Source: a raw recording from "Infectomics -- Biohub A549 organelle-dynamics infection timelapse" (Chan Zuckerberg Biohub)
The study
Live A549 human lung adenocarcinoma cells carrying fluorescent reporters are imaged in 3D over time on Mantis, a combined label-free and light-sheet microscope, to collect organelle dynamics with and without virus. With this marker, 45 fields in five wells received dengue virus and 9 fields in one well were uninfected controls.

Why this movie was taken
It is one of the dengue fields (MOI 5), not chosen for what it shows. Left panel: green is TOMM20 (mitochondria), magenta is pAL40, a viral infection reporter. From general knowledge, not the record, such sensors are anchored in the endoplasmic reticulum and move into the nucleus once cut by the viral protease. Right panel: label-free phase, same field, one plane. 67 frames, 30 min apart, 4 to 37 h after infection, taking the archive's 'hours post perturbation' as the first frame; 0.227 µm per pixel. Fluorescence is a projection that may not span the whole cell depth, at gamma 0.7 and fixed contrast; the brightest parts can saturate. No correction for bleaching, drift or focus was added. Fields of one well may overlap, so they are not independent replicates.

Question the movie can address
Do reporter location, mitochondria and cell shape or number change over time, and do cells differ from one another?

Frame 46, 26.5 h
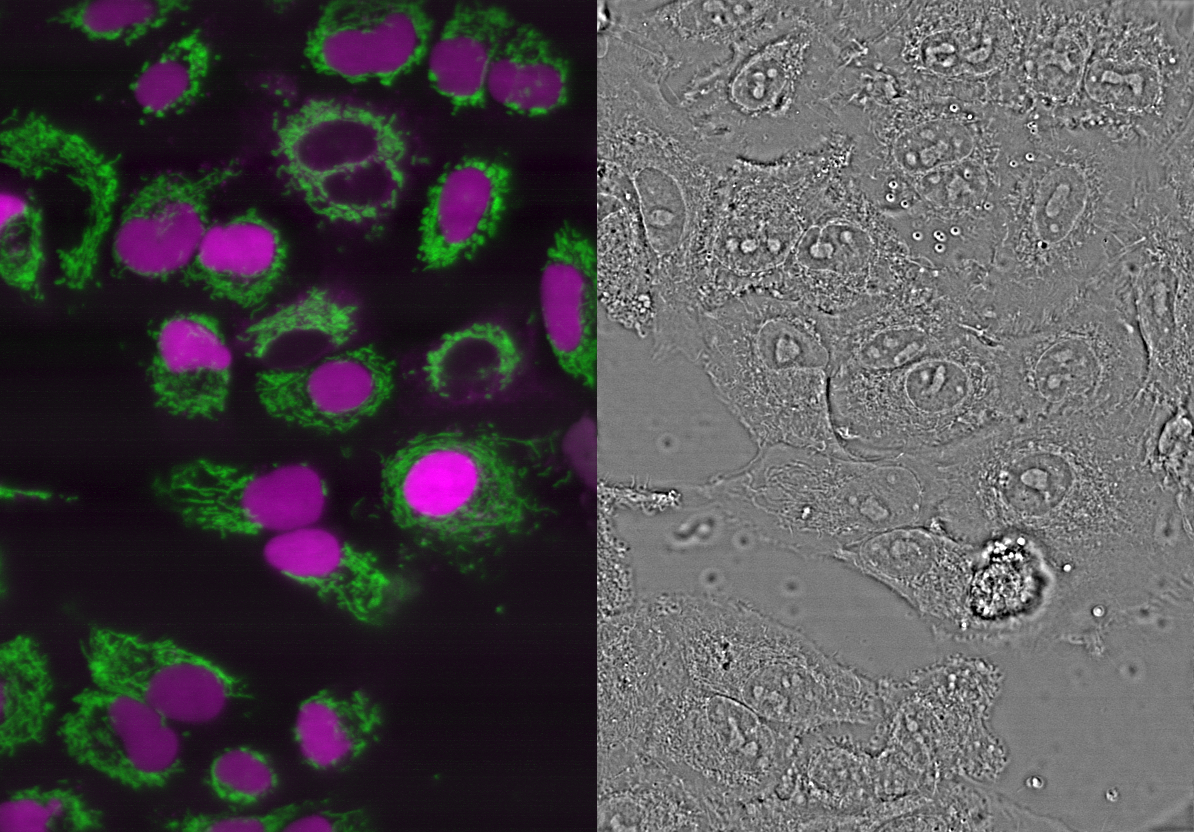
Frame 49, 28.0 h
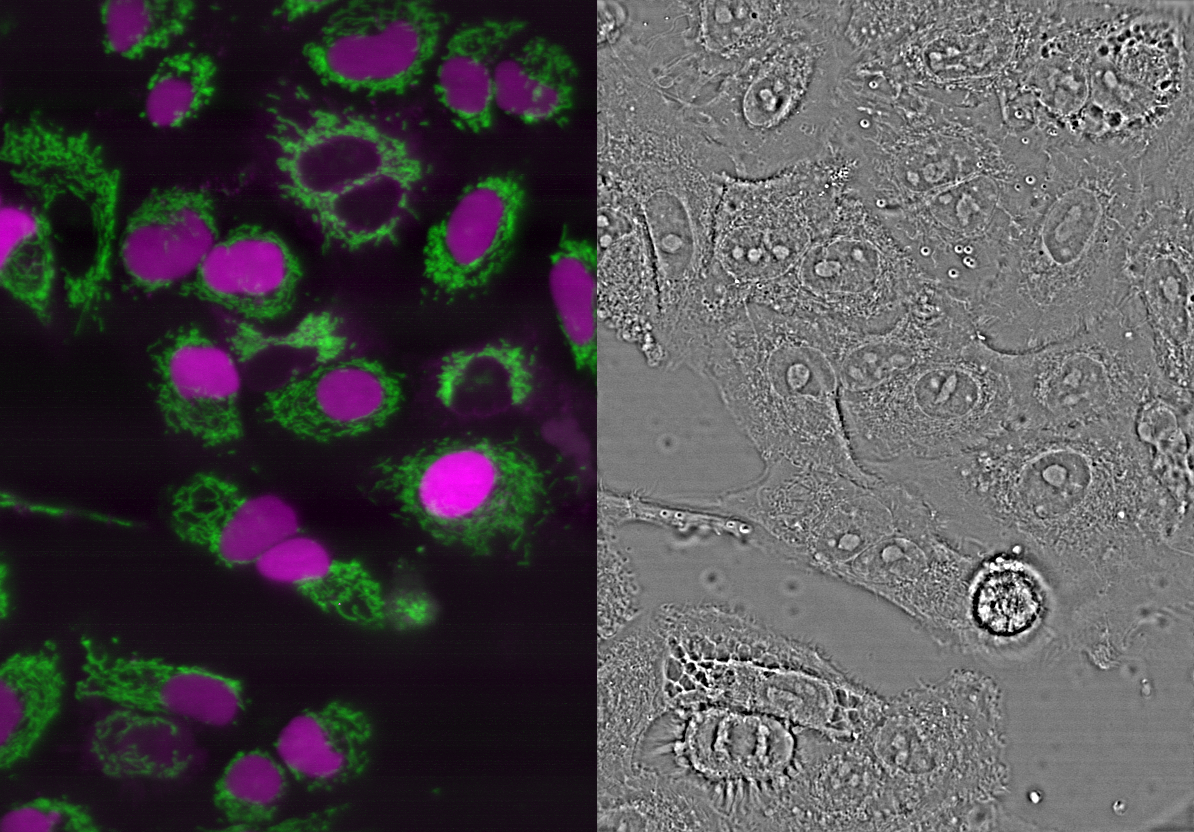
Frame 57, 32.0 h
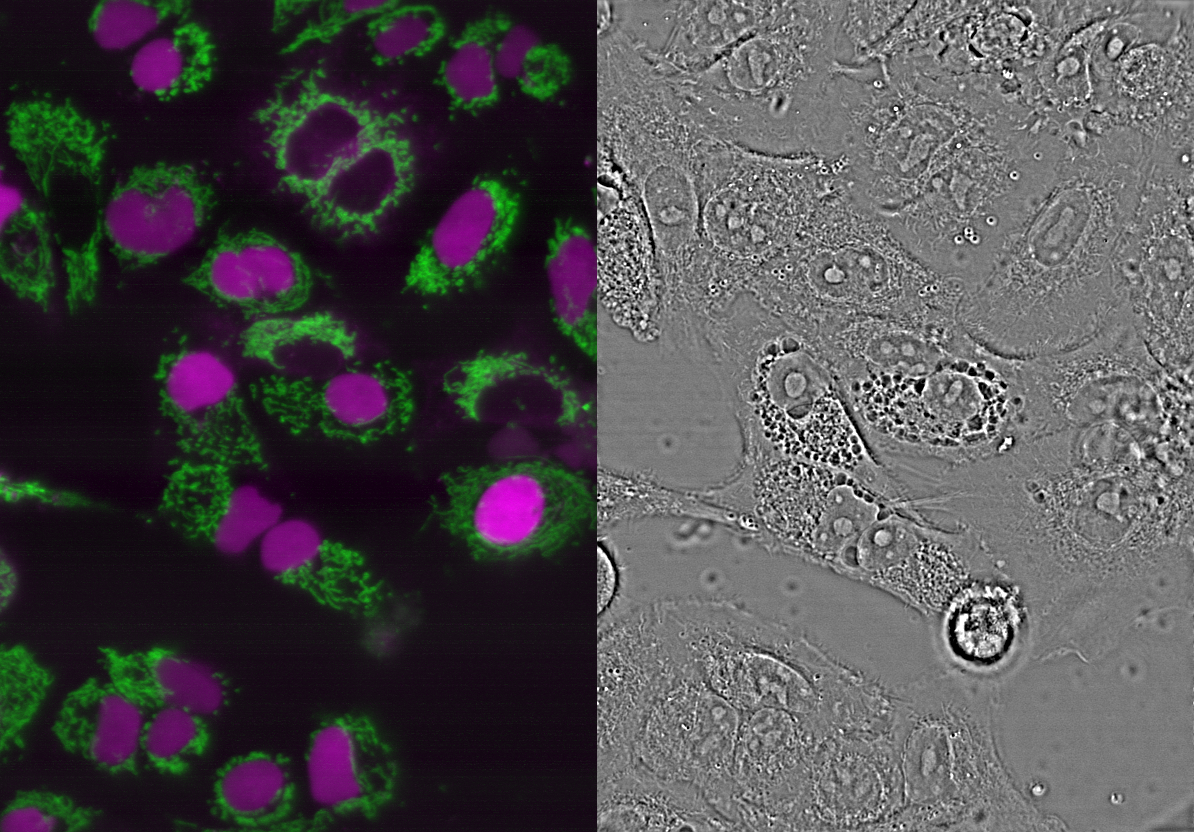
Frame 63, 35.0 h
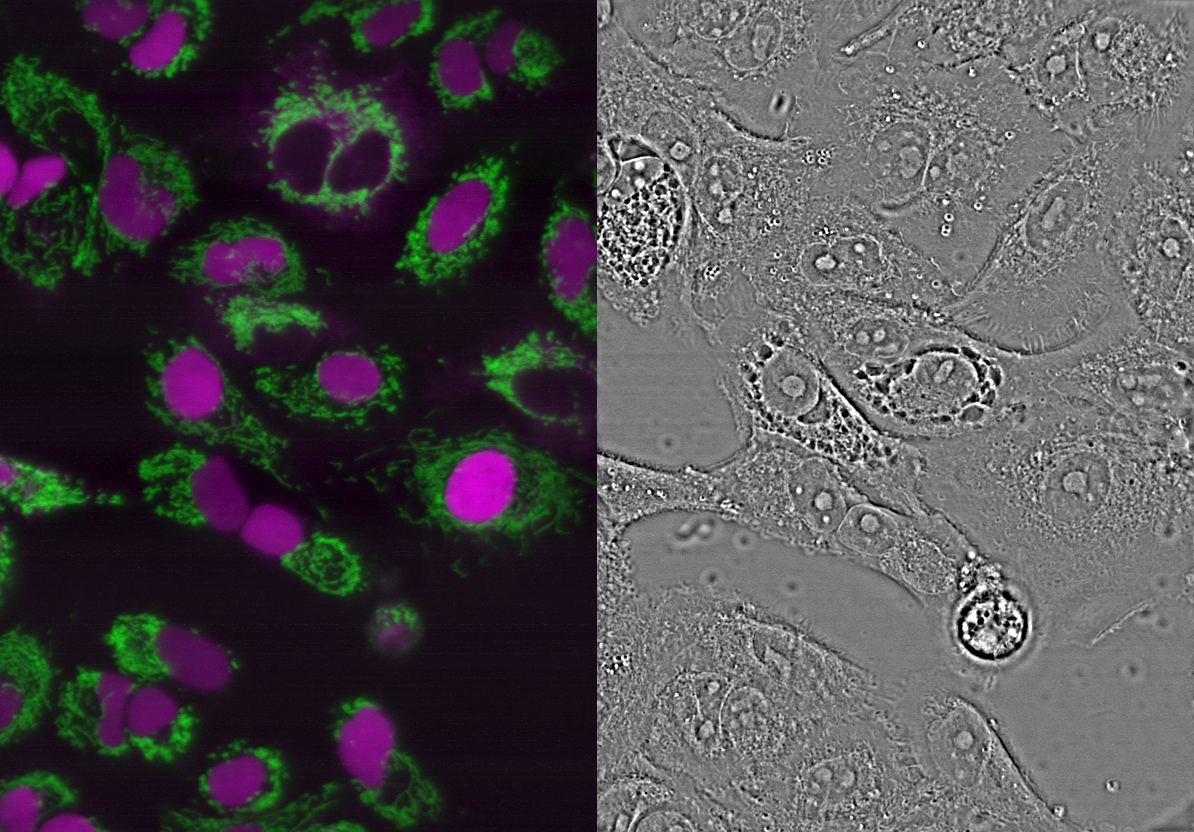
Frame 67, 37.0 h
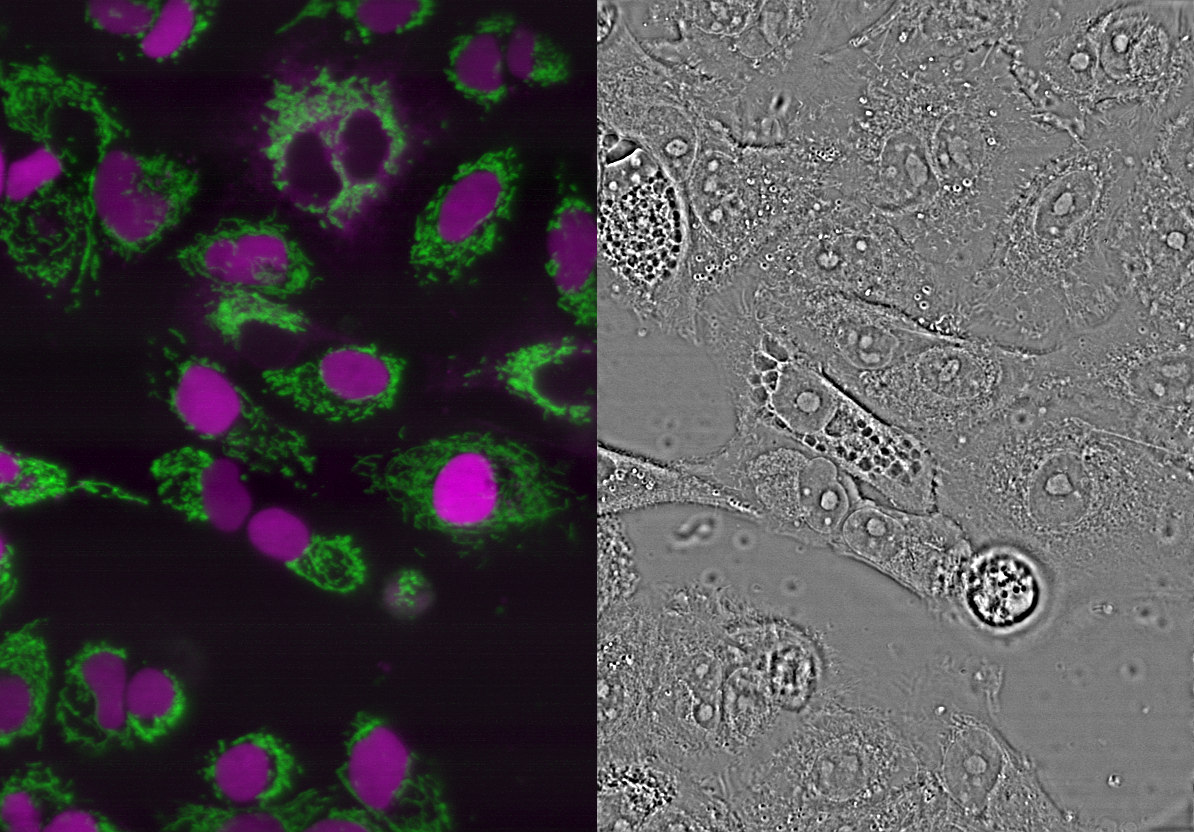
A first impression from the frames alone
Vacuolation comes in reversible episodes, appears in touching cells in sequence and skips the dark-nucleus cells between them. Seen: vacuoles fill the lower-left cell and upper-right pair at 27-28 h, the corpse-side sister by 29.5-31 h, then the left cell and moderately labelled cell by 31-32 h. Most clear within a few hours, whereas the upper-left edge cell stays full from about 33 h to 37 h. The dark-nucleus daughter pressed against the moderately labelled cell never vacuolates. Inference: the trigger needs something present in sensor-positive cells, but is episodic rather than a one-way step to death. The order among contacting cells could reflect a shared signal, a medium change or chance. Known: Zika virus, a relative, induces large vacuoles in other human cells. The sequence and the recovery are the unusual parts; the membrane source is unknown.

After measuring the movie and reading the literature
Dengue-exposed cells fill with vacuoles, often reversibly
About a day after dengue virus was added, some human lung cells filled with large clear vacuoles; of 15 such cells followed closely, 9 lost the vacuoles again (2 of these 9 died hours later), and no such cell was seen in two uninfected control movies.

Two parts of the claim are not established. Spread between touching cells failed both tests (p=0.12 and p=0.31; 8 cells), and the first two sites lie at opposite ends of the field. Sparing of dark-nucleus cells rests on 0 of 4 against 8 of 16 (p=0.12), and a texture score actually rose in three of those four, probably from neighbours. The tests that would settle cause (more control wells, viral stain, organelle markers, 3D stacks) cannot be run here.

What is seen is that cells which looked normal become packed with large clear vacuoles from about 26.5 h, and some lose them. In this movie 7 cells fill clearly. Five clear: the lower-left cell (26.5-32 h), the upper-right pair (27.5 to 31-32 h), the corpse-side sister (29.5-32 h) and the moderately labelled cell (31-35.5 h). The left and edge cells are still full at 37 h.

Vacuolation appears in 3 of 3 other dengue fields, each from another well, and in 0 of 2 control fields from a single well. Reversal repeats in A4, where 4 of 6 followed cells cleared and 2 were clearing. The one cell followed in B4 and the one in B2 did not clear. Altogether 9 of 15 followed cells cleared; they were chosen because they were conspicuous, so this is not a rate.

Clearance is not proof of recovery. Two of the 9 died later: the lower-left cell at 36 h, about 4 h after clearing, and an A4 cell at 33.5 h.

Reporter state does not explain who vacuolates. The brightest nucleus never did, while a nearly unlabelled A4 cell and a magenta-free B2 cell did. Those two probably lack the reporter, so their infection status is unknown, and the B2 vacuoles may be a different kind.

The most likely reading is a cytopathic swelling of an internal membrane compartment associated with dengue exposure, reversible in some cells. Mitochondria are displaced but do not outline the vacuoles; the source and mechanism are untested. The fluorescence projection cannot create the effect, but phase is one plane, so some apparent clearance could be movement out of plane. Sharp nucleoli and neighbours that stay vacuolated in the same frames make that unlikely for all the cells.

Dengue vacuoles are known (PMC5342458), Zika vacuoles are described as leading to paraptosis-like death, and transient viral vacuoles are known for BK polyomavirus (PMC11581322). What remains possibly new is the clearance in single dengue-exposed cells. Whole-field blob counts did not separate dengue from control, so blind per-cell scoring across all fields is the next test.

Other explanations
1. Well-specific handling, medium or temperature: about 15%. For: three A4 cells began within about 30 min at f50; only one control well exists. Against: onsets differ by many hours within and between four wells.
2. Signal between touching cells, as a contribution: about 15%. For: a chain of contacting cells in main and touching pairs in A4. Against: first two sites at opposite ends; p=0.12 and 0.31. Sister cells often touch, so shared infection age fits as well. Not excluded: 8 cells give little power.
3. Vacuolation requires a sensor-positive cell: about 15%. Against: 1 nearly unlabelled A4 cell filled and cleared, and 1 B2 cell with TOMM20 but no magenta filled. They probably lack reporter (inference), so infection in them is unknown; the B2 vacuoles are rounder and darker, beside a dying cell, and may be another kind. Sparing of cells with uncut cytoplasmic sensor is neither shown nor excluded.
4. Vacuoles moving out of the single phase plane: about 10% for a given clearance. Against: nucleoli remain sharp and neighbours keep vacuoles in the same frames; several cells do it. The 3D stack, which would decide, is not available here.

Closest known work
Nearest opened: PMC5342458 (review, passages read): dengue and West Nile viruses induce vacuoles, presumably from endoplasmic reticulum, mechanism unknown; pathogen-induced vacuolation is placed with irreversible kinds, though SV40 has a transient early wave. Same: dengue vacuoles. Left as new: clearance in individual dengue-exposed cells.
PMC11581322 (passages read): BK polyomavirus causes transient endo-lysosomal vacuoles in some cells, and a late wave mainly next to lysed cells. Same: transient, virus-associated. Different: DNA virus, kidney cells, driven by massive virus uptake.
PMC6971992 (review, passages read), PMC7508361 (passages read), PMC9555206 (passages read): Zika vacuolation, described as ER-derived or paraptosis-like. Different: related virus; no reversal in the passages read.
PMC5470047 (Zika, 2017): tried, not available.
PMC8121593 (abstract only): dengue-exposed monocytic phagocytes vacuolate, TNF-alpha involved; different cells.
Zargar 2011 (dengue in Vero cells), cited in PMC5342458: not opened.

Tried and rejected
Needed but not possible here: other control wells, 3D stacks, organelle and viral stains, blind scoring of all 54 fields.
Whole-field dark-blob counts do not separate dengue from control and are higher in controls (late means 386-478 versus 484-494). Clustered-blob area rises late in dengue (window means about 1,200-2,700 square micrometres versus 1,200-1,500 in controls) but overlaps and includes corpses. A check failed; a check's score table read the wrong panel and is discarded, replaced by a check. The neighbour tests use eye-read onsets from one movie, include the ambiguous sister and treat sisters as independent.
Artefact check: fluorescence projection and gamma do not bear on the vacuoles, which are seen in phase; the phase panel is one plane, so movement out of plane is possible for single cells. Frames are 30 min apart, so onset and clearance are known only to that step. Excerpting: controls were viewed at 12 of 67 frames, at gaps of 2.5-3.5 h, so an episode shorter than that could be missed.

